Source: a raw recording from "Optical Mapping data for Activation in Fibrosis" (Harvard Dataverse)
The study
A collection of optical activation maps of paced atria from 7 animals, 3 control and 4 with a history of persistent atrial fibrillation (AF), each paced from four sites. The keyword is atrial fibrosis.

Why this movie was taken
It is one recording of that set, not chosen for its content. It shows the left atrial roof (epicardium) of an isolated, perfused goat heart, animal G19004, after at least 6 months of induced persistent AF; any arrhythmia was shocked away before pacing. Voltage dye di-4-ANEPPS; blebbistatin suppresses contraction. Pacing is from the 'left' electrode (appendage side; may not match screen left): an S1 train every 500-600 ms, then one premature S2. Stimulus instants are not given; the authors' analysis windows, from movie start, are 0-199 ms (last S1) and 319-439 ms (S2; listed coupling 270 ms, unverified). Left panel: raw fluorescence. Right: same field, -dF/F against the first 40 ms, black -0.4% to white 3.5%, brighter = depolarised, lightly Gaussian-smoothed. Field 17 x 17 mm; 500 frames, 1.98 ms each (6 camera frames averaged), covering 4.051-5.041 s of an 8 s recording. Dim areas are noisy; drift and motion are uncorrected.

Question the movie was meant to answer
When and where does the mapped surface depolarise during pacing from this site, and how do the S1 and S2 periods compare?

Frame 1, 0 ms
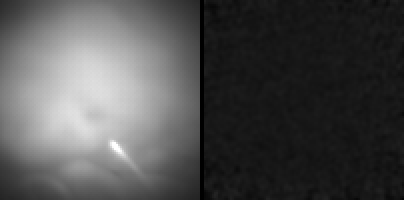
The left atrial roof is a thin sheet of myocytes joined by gap junctions, and at this instant it shows no activation front, most likely because its cells are at or near resting potential between paced beats. The -dF/F map is uniformly near zero, with only fine noise that worsens where the tissue is dim. Because the first 40 ms define that zero, flatness alone cannot prove full repolarisation.

Normally, a stimulus opens sodium channels in cells beneath the electrode. Current then passes through connexin channels to bring neighbours to threshold, so depolarisation spreads as a wave, faster along fibres than across them. Calcium current sustains each action potential until potassium currents repolarise the cell and sodium channels recover. Di-4-ANEPPS in the membranes reports this as a fluorescence drop, plotted inverted, while blebbistatin uncouples it from contraction.

This goat atrium spent at least six months in AF. In other work, such remodelling shortens refractoriness and adds collagen between muscle bundles, which can slow or divert conduction; fibrosis itself is not visible here. The last S1 should test conduction through recovered tissue, and the premature S2 through tissue with less time to recover, where delay or block is more likely.

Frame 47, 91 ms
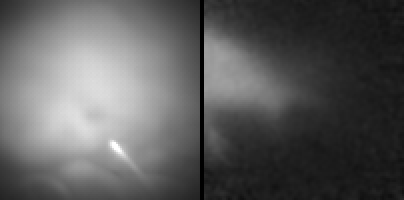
The last S1 beat has reached the mapped roof: myocytes along one margin of the field have depolarised and are exciting their neighbours, probably by sodium current passed through gap junctions. The sheet was still quiescent at 61 ms, which supports the earlier reading of rest. By 75 ms a wedge had entered from that margin, so the stimulus was probably delivered outside the field, compatible with the appendage-side electrode.

Spread is uneven. The wedge's tip advances about 4 mm in 16 ms, an apparent 0.2-0.3 m/s, slow for atrium, and its upper flank widens by about 2 mm, but its lower flank barely moves. Below that flank, a separate faint patch now activates at the same margin, with weakly depolarised tissue between. This suggests slow conduction or local block across the flank, with excitation arriving by another route, around it or from a deeper layer. Fibre direction or collagen could cause this; neither is visible. Cells behind the front remain depolarised.

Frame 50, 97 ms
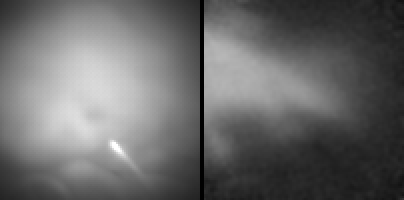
The S1 wave now runs much faster along one narrow tract than to either side, so conduction in this roof is strongly directional. The wedge's tip extends about 4-5 mm in 6 ms, an apparent 0.6-0.9 m/s, so the earlier 0.2-0.3 m/s does not describe the whole beat. Myocytes along the tract probably lie end to end, where gap junctions pass current most easily. However, they brighten along much of its length together, so a wave surfacing from a deeper bundle could also look this fast.

The upper flank stays sharp and nearly still, while cells beyond it, near the entry margin and beside the tip, depolarise weakly. That weak signal may be early upstroke, deeper activation or scattered light. Below, a small lobe of excitation pushes out about 1 mm, and the separate marginal patch strengthens slightly. The gap between patch and wedge remains weakly depolarised, supporting delay there, though lasting block is not shown.

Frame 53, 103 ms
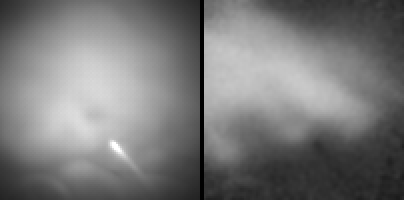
The S1 wave is now recruiting the roof sideways as well as along the fast tract, so the upper flank was a delay and not lasting block. Cells beyond that flank, nearest the entry margin, depolarise strongly within about 6 ms, and the boundary shifts roughly 2-3 mm. They had already been weakly depolarised, which favours early upstroke or prior activation of deeper layers over scattered light alone. Farther along, a broad area beside the tip rises together but only partway, again compatible with activation from below.

The tip advances about 3 mm, an apparent 0.5 m/s, slightly slower than before. On the lower side, the small lobe and the marginal patch strengthen and extend only slightly, while the gap between them fills partially; most tissue below remains at rest. The dark notch between lobe and tip overlaps a glare streak that would dilute dF/F, so it is not evidence of block.

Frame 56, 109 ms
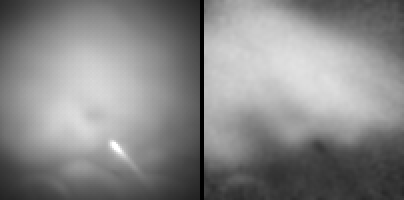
The S1 wave completes its crossing of the roof along the fast tract and recruits the broad area beside it, while the tissue below still waits. That area was only partly depolarised at 103 ms. Over the next 6 ms its myocytes brighten mostly in place, reaching nearly the tract's level, while a sharp outer edge forms parallel to the tract. A two-step rise like this is expected if the dye signal sums several cell layers and deeper fibres fire before the surface ones, though slow sideways spread blurred by scattered light could look similar. Beyond the edge, the far corner is already rising, to roughly 0.9%, but lags the area beside the tract.

The tip reaches the opposite margin, so its speed can no longer be followed. Near the entry margin, the separate patch widens and largely joins the wedge, leaving a less depolarised cleft between patch and lobe; this again favours delay there. The rest of the lower border moves less than about 0.5 mm beside strongly depolarised cells, suggesting weak coupling or a fibre boundary. Lasting block is not yet shown.

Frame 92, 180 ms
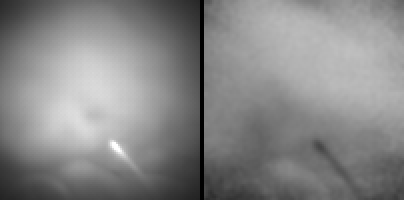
The S1 wave has now recruited most of the roof, and its myocytes are shifting from upstroke to repolarisation. The far corner beyond the fast tract depolarises within 12 ms, so it was only late.

The lower border was a delay too, not lasting isolation. Its entry-margin end had already fired through the marginal patch. The rest is now reached from the exit half: a small spot about 4 mm below the tract, beside the glare streak, fires at 110-118 ms and spreads toward the exit side. A steep upstroke then creeps back along the lower middle between 134 and 150 ms, about 3-4 mm at an apparent 0.2 m/s, and dies out short of the entry margin, next to tissue that had already fired. This ordered march is hard to explain by motion, although the signal is weak and follows visible surface contours. Excitation probably crosses beneath a poorly coupled boundary or detours around it.

From about 130 ms, the strongly activated region fades smoothly, much more slowly than it rose, as expected when potassium currents overtake calcium current. The fast tract and far side remain more depolarised than the entry side and cleft at 180 ms, partly because they fired later. Residual depolarisation more than 100 ms after entry shows that recovery is incomplete.

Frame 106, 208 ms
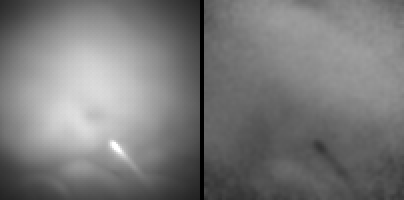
The roof's myocytes are still repolarising together, with potassium currents probably outweighing the waning calcium current. Over 28 ms the fast tract and far side lose roughly a quarter of their remaining signal, smoothly and without a sharp recovery front, whereas their upstrokes took only a few milliseconds. Neighbouring cells share current through gap junctions, which tends to even out recovery, and summing over depth would blur it further.

The tract and far side stay more depolarised than the entry side and the cleft, with the border between them nearly fixed. Firing order cannot fully explain this: the tissue below the tract activated later yet looks dimmer, so a smaller dye signal there, or shorter action potentials, probably contributes. The arcs near that margin fade too, compatible with repolarisation but not excluding motion.

No second front appears. Signal remains above the starting baseline almost everywhere, so recovery looks incomplete, although uncorrected drift could add to it.

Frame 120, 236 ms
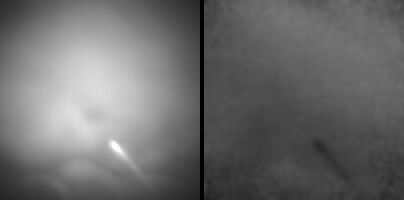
The roof's myocytes are moving further down their repolarisation, and the slope has steepened slightly where most signal remained. Over these 28 ms the fast tract and far side lose roughly a third or more of their remaining signal, against about a quarter in the previous interval. The entry side and cleft, already lower, lose less in absolute terms, so the border between the regions softens in place. This fits late repolarisation, when calcium current has largely closed and inward-rectifier potassium current probably adds to the delayed rectifiers.

The narrowing difference suggests that the later-firing far side is catching up, but a smaller dye signal on the entry side would also make the regions converge as both approach baseline.

No new front appears, so S2 has not reached this surface. A low, broad residual remains even in tissue that fired first. It could be an unfinished action potential tail or drift, so the map cannot say how many sodium channels have recovered.

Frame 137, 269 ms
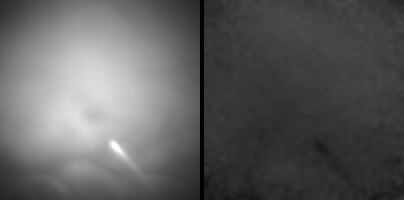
The roof's myocytes are now late in repolarisation and converging on a common potential, with inward-rectifier potassium current probably doing much of the final work. Over 33 ms the fast tract and far side lose about half of their remaining signal, smoothly and with no travelling edge. The entry side and cleft fall less in absolute terms, so the contrast that dominated since 180 ms has almost gone, and the faint arcs below fade with it.

This supports the earlier view that much of the contrast came from cells at different points or sizes of the same recovery, not from tissue that failed to repolarise. It still cannot separate late firing from a larger dye signal.

A low residual, roughly 0.5%, persists nearly everywhere about 190 ms after the wave entered. It may be a slow action potential tail or drift. No S2 front is visible, so how excitable these cells have become remains untested.

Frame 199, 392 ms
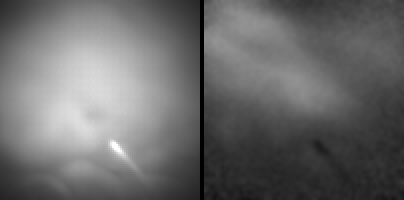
The premature S2 beat enters from the same margin as S1 but nearly stalls before it recruits the roof, most likely because sodium channels near entry have not fully recovered. By 331 ms the map had returned close to baseline, so the earlier residual was mostly action potential tail. S2 enters at about 340-345 ms, roughly 270 ms after S1's entry, compatible with the listed coupling.

Its tongue is thin and weak. The tip gains about 3 mm from 350 to 372 ms, an apparent 0.1-0.2 m/s, and cells behind it rise so slowly that they reach only about half their S1 height by 392 ms. From about 374 ms, steeper upstrokes begin at the upper flank near the entry margin. Between 382 and 392 ms the tissue beyond that flank, the tract and the far side rise almost together across a darker gap, sooner than the tongue's earlier pace would allow. Another route or a deeper layer probably delivers this excitation.

Below the tongue, S1's order is not repeated. The lower part of the entry wedge and the marginal patch, which S1 raised within about 30 ms of entry, rise only slowly, to about a quarter of their S1 height. Conduction there may be failing, but so far it could still be delayed.

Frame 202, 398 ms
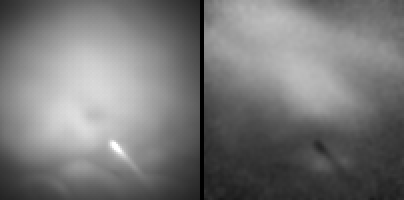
The S2 beat is now depolarising the upper roof more in place than by advancing. Over 6 ms, cells along the fast tract and beyond its upper flank rise together, from roughly half to about two-thirds of the display range, while the tip gains only about 1 mm. Their upstrokes are about as steep as in S1, so the weak signal at 392 ms was partly an unfinished upstroke, and the slowing was concentrated near entry. The far side strengthens as well. The darker gap between it and the tract fills near the entry side but stays open as a dark wedge toward the exit margin. This fits layers firing out of step, with surface cells following deeper ones, although slow sideways spread blurred by scattered light remains possible.

Below the tract, the border still barely moves, yet a small separate patch appears at 394 ms and grows through 398 ms, about 4 mm away across dimmer tissue. It lies where S1 also first fired below the tract, beside the glare streak, which favours real excitation, perhaps a breakthrough from a deeper layer, over motion.

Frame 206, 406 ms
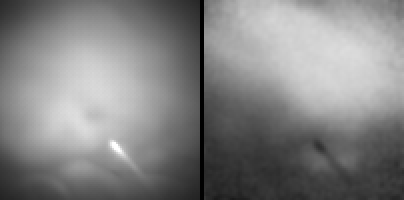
The S2 beat now closes the last resting pocket of the upper roof, where excitation coming along the fast tract meets excitation on the far side. Over 8 ms the sides of the dark wedge close in and its apex retreats to the exit margin, as expected when cells receive current from two fronts at once, although deeper fibres firing beneath could help. At that margin the far side fired about 4-8 ms before the tract's end, the reverse of S1's order, so S2 did not simply repeat S1's route more slowly. The area reaches roughly four-fifths of the display range, so delayed tissue could still respond strongly.

S2 has taken about 55-60 ms from entry to the opposite margin, against 35-40 ms for S1. The extra delay built up near entry; from the upper entry flank onward both beats took about 10-20 ms. Incompletely recovered sodium channels close to the entry margin would explain this, since the rest of the roof, reached later, conducts well.

The lower border still barely moves. The small patch spreads toward the exit side, across the glare streak, and reaches about 60% of its local S1 height, which strengthens the case for real local activation.

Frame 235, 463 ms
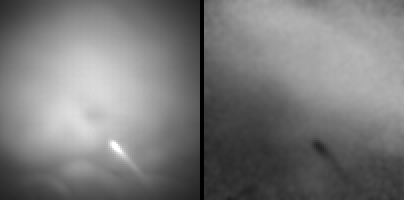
The S2 wave is now exciting the exit half of the tissue below the border while the upper roof begins to repolarise. By 416 ms, myocytes along the exit margin have depolarised about 3 mm farther down. The resting pocket between them and the tract then shrinks and partly fills by 436 ms, so excitation again gets below the border on the exit side, by a detour or from a deeper layer.

Its return toward the entry side fails. From the small patch, a weak upstroke shifts toward the lower margin by about 415-423 ms and then fades, near where S1's returning wave passed on its way toward the entry side. Beyond that point, and in the marginal patch and lower entry wedge that S1 fired within about 30 ms, tissue shows only a slow, smooth rise to roughly a fifth to two-fifths of its S1 height, with no upstroke of its own some 120 ms after S2's entry. Local S2 block is now the likely reading, probably where incompletely recovered sodium channels meet weak coupling, although a response too small to detect remains possible.

From about 416 ms, the upper roof fades smoothly, losing roughly a quarter of its signal as potassium currents probably gain.

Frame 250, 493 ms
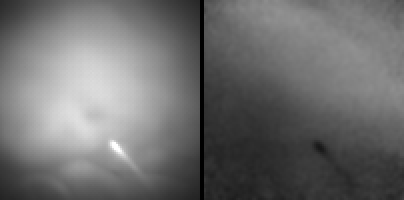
The roof's myocytes are now repolarising together from S2, with potassium currents probably outweighing waning calcium current. Over 30 ms the upper roof loses roughly a quarter of its signal, smoothly and without a recovery front. S1 faded at a similar fractional rate at a comparable time after entry, so S2's slow entry has no obvious counterpart in slow recovery here. The entry side of the tract is dimmer than the exit side largely because it rose to only a little over half of its S1 height; earlier firing there adds to the bias.

The excitation that reached the lower exit region goes no farther: that region fades, and tissue toward the entry side dims slightly instead of rising. About 150 ms after S2 entered, this strengthens the case for local block, without excluding a response too small to detect. Its faint signal falls with the upper roof's, compatible with scattered light or weak electrotonic depolarisation. No re-entrant front appears.

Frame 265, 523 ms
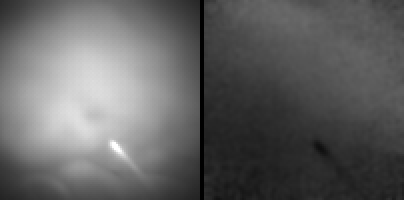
The roof's myocytes are in the steeper, late part of repolarisation from S2, with inward-rectifier potassium current probably joining the delayed rectifiers as calcium current closes. Over 30 ms the upper roof loses roughly 40% of its remaining signal, against about a quarter in the previous interval, smoothly and without a recovery front. The lower border softens in place, and the strongest remaining signal lies toward the exit side, where S2 arrived late.

The optical action potential is modestly shorter in S2 where the roof fired well: upstroke to half recovery takes about 100-115 ms in the tract, upper roof and far side, against 113-123 ms in S1. Premature beats usually shorten action potentials in other work. The shortening, about 10-12 ms, partly offsets the later arrival there, 10-25 ms later relative to entry than in S1. Near entry the optical duration hardly changes, but slow summed upstrokes make it unreliable.

The tissue below the border toward the entry side only drifts down toward baseline, about 180 ms after S2 entered. A late response there is now less likely, favouring local block. No re-entrant front or extra beat appears.

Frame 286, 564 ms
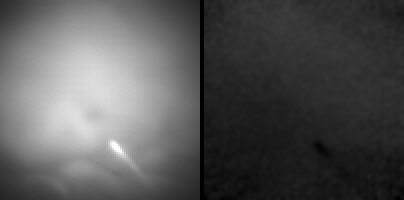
The roof's myocytes are finishing their repolarisation from S2 and converging on rest, with inward-rectifier potassium current probably carrying most of the final outward charge. Over 41 ms the upper roof loses more than half of its remaining signal, smoothly and without a recovery edge, falling to about 0.4% above baseline. The exit-side bias nearly vanishes, as it did late in S1, which fits later-firing cells catching up, although regions with different dye signal would also converge.

Below the lower border, tissue toward the entry side is now close to baseline about 225 ms after S2 entered, without ever showing an upstroke of its own. Its faint signal rose and fell alongside the tissue above it, so a delayed beat is unlikely. It extended several millimetres below the border, rather far for electrotonic spread alone, so scattered light from the large active area or a weak response of deeper layers probably contributed. Local S2 block at the surface remains the favoured reading.

Re-entry needs a surviving wavefront to meet recovered cells. Recovery is now nearly complete, but no such front is visible on this surface.

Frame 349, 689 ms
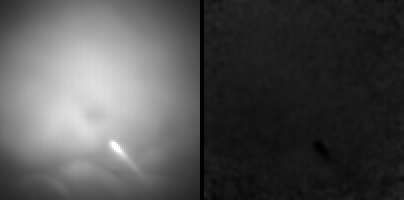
The roof's myocytes have finished repolarising from S2 and now sit at or near resting potential, where inward-rectifier potassium current probably holds them. The last 0.4% or so of signal decays smoothly and ever more slowly. Most of it is gone by 606-626 ms, and from about 647 ms the map stays near its starting baseline, about 300 ms after S2 entered. That return indicates the late residual was mainly action potential tail, not lasting drift, as after S1. The exit-side bias vanishes too, so no region appears to stay depolarised.

No front crosses the surface during this recovery. The tissue below the lower border shows no late upstroke, which leaves local S2 block the best reading there, though an undetectably small response earlier remains possible. Slow conduction and probable block therefore did not start visible re-entry after this premature beat; a circuit outside the field would be seen only if it re-excited this surface. Sodium channels have probably recovered, but only another stimulus would test that.

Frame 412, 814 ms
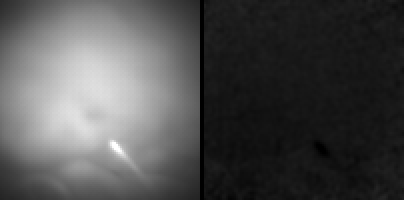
The roof's myocytes stay electrically quiet for these 125 ms, probably at resting potential with inward-rectifier potassium current holding them there. The -dF/F map stays flat near its starting baseline, with only noise in the dim tissue, and no front enters or arises within the field up to about 470 ms after S2 entered.

This silence extends the earlier conclusion. A circuit hidden outside the field or in deeper layers should have re-excited this recovered surface if it were conducting into it, so sustained re-entry from this S2 is now unlikely. No spontaneous beat appears either. The sinus node, if still driving the atria, would probably fire later, because paced beats that reach it reset its rhythm. Afterdepolarisations too small to rise above the noise cannot be excluded. The slow conduction and probable local block seen during S2 therefore left no visible lasting activity, and quiet tissue cannot show whether they persist.

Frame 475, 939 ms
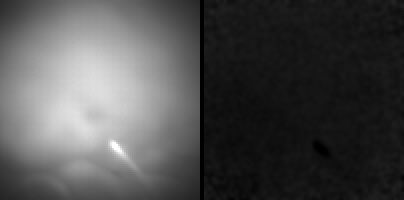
The roof's myocytes remain at rest, with no front entering or arising, so the tissue stays electrically quiet to about 590-600 ms after S2 entered. Fluctuations in the -dF/F map are no larger than its frame-to-frame noise, and the near-baseline level gives no sign of a slow depolarisation across the sheet.

The pause now roughly matches or exceeds the 500-600 ms S1 interval, so no further paced beat has captured this surface and no intrinsic pacemaker has driven it yet. In other work, AF in goat atria remodelled for 3-4 weeks reactivates each site roughly every 125 ms (calculated from cycle-length variability in PMC6072874). The surface has been quiet for nearly 300 ms since it settled near baseline, time for about two such cycles, which argues further against S2 having started AF here. Sodium channels have probably recovered fully, but the slow conduction and probable block cannot be retested without another stimulus.

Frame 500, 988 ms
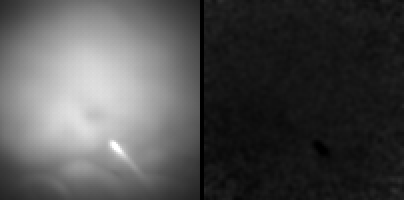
The roof's myocytes stay at rest to the end of the movie, about 645 ms after S2 entered. The -dF/F map shows only noise and no front, so neither another paced beat nor an intrinsic pacemaker has captured this surface. The pause now exceeds the 500-600 ms S1 interval, which fits pacing having stopped after S2 and weighs further against S2 having started AF.

Across the movie, both beats entered from the same margin, but they spread differently. S1 ran along the fast tract to the opposite margin in 35-40 ms, fired the lower entry side early through a marginal patch and raised the lower middle last. S2 nearly stalled near entry, then the upper roof rose within about 10 ms and the far side reached the exit margin before the tract's end, 55-60 ms after entry. The lower entry side never fired clearly. Incompletely recovered sodium channels meeting weak coupling probably explain the local slowing and likely block, though fibrosis, fibre direction and deeper layers cannot be separated here. One premature beat without visible re-entry does not show that this atrium resists AF.

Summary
Atrial myocytes fire when gap-junction current brings them to threshold. Their sodium channels must then recover before they can conduct well again.

The roof was quiescent until S1 entered from one margin at about 69 ms. S1 ran along a fast tract, reached the opposite margin by about 107 ms and recruited the far corner soon after. Below the tract, a separate patch at the entry margin fired by about 97 ms. The exit half followed at 110-126 ms, and a slow wave crept back along the lower middle at 134-150 ms, suggesting poorly coupled tissue crossed by detour or from a deeper layer. The roof then repolarised smoothly, nearing baseline by 331 ms.

S2 entered the same margin at about 342 ms and nearly stalled for 30-40 ms. The upper roof then rose almost together, half-activated at 390-398 ms, and the last pocket closed near 406 ms. S2 excited the exit half below the border by 416-436 ms but produced no clear upstroke on the entry side below. Incompletely recovered sodium channels and weak coupling probably explain this. Repolarisation finished by about 647 ms, and the surface stayed quiet to 988 ms.

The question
The movie answers partly. The surface depolarises from one margin in both beats, from about 69 ms (S1) and 342 ms (S2). S1 crosses in 35-40 ms and eventually raises most of the roof (180 ms). S2 needs 55-60 ms. The extra delay arises in the first few millimetres, where S2 runs at about 0.13 m/s against 0.25 m/s for S1; from the upper entry flank on, both beats take about 10-20 ms. The order at the exit margin reverses: tract first in S1, far side first in S2. In about 30% of the field, on the lower entry side, S2's signal stays below half of S1's, without an upstroke of its own (398-523 ms), so local block is likely. Both beats fall within the authors' windows.

In two control goats of the set, paced from the same-named site, S2 followed at shorter intervals (about 190 and 210 ms) and still largely repeated S1's spread across the measurable field. Other AF goats varied, so this comparison is only suggestive. Stimulus instants are not given, so latency from the electrode is unknown. Summed layers, weak signal and motion limit local activation times, and nothing here attributes the differences to fibrosis.

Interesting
1. The lower entry side fires early in S1 but probably blocks in S2. It may be a region of weak coupling or abrupt fibre change whose safety margin fails in incompletely recovered tissue. I am confident that S2's response there is much weaker, and moderately confident that it is block. Pacing from the other sites and at stepped coupling intervals, then histology for collagen, fibre direction and connexins, would test this.

2. After stalling near entry, S2 raises the upper roof more synchronously than S1 does (about 8 against 18 ms), and a spot below the tract fires across dimmer tissue at the same site in both beats. Deeper layers may carry the wave ahead of the surface. Confidence is moderate, because scattered light could blur slow sideways spread. Simultaneous endocardial and epicardial mapping, or transmural needle electrodes, would separate these.

3. Over the upper roof and far side, S2's optical action potentials are about 10-12 ms shorter than S1's, partly offsetting arrival that is 10-25 ms later relative to entry. Confidence is moderate, because uncorrected motion and summed layers affect the traces. Microelectrode recordings could measure action potential duration at each site.

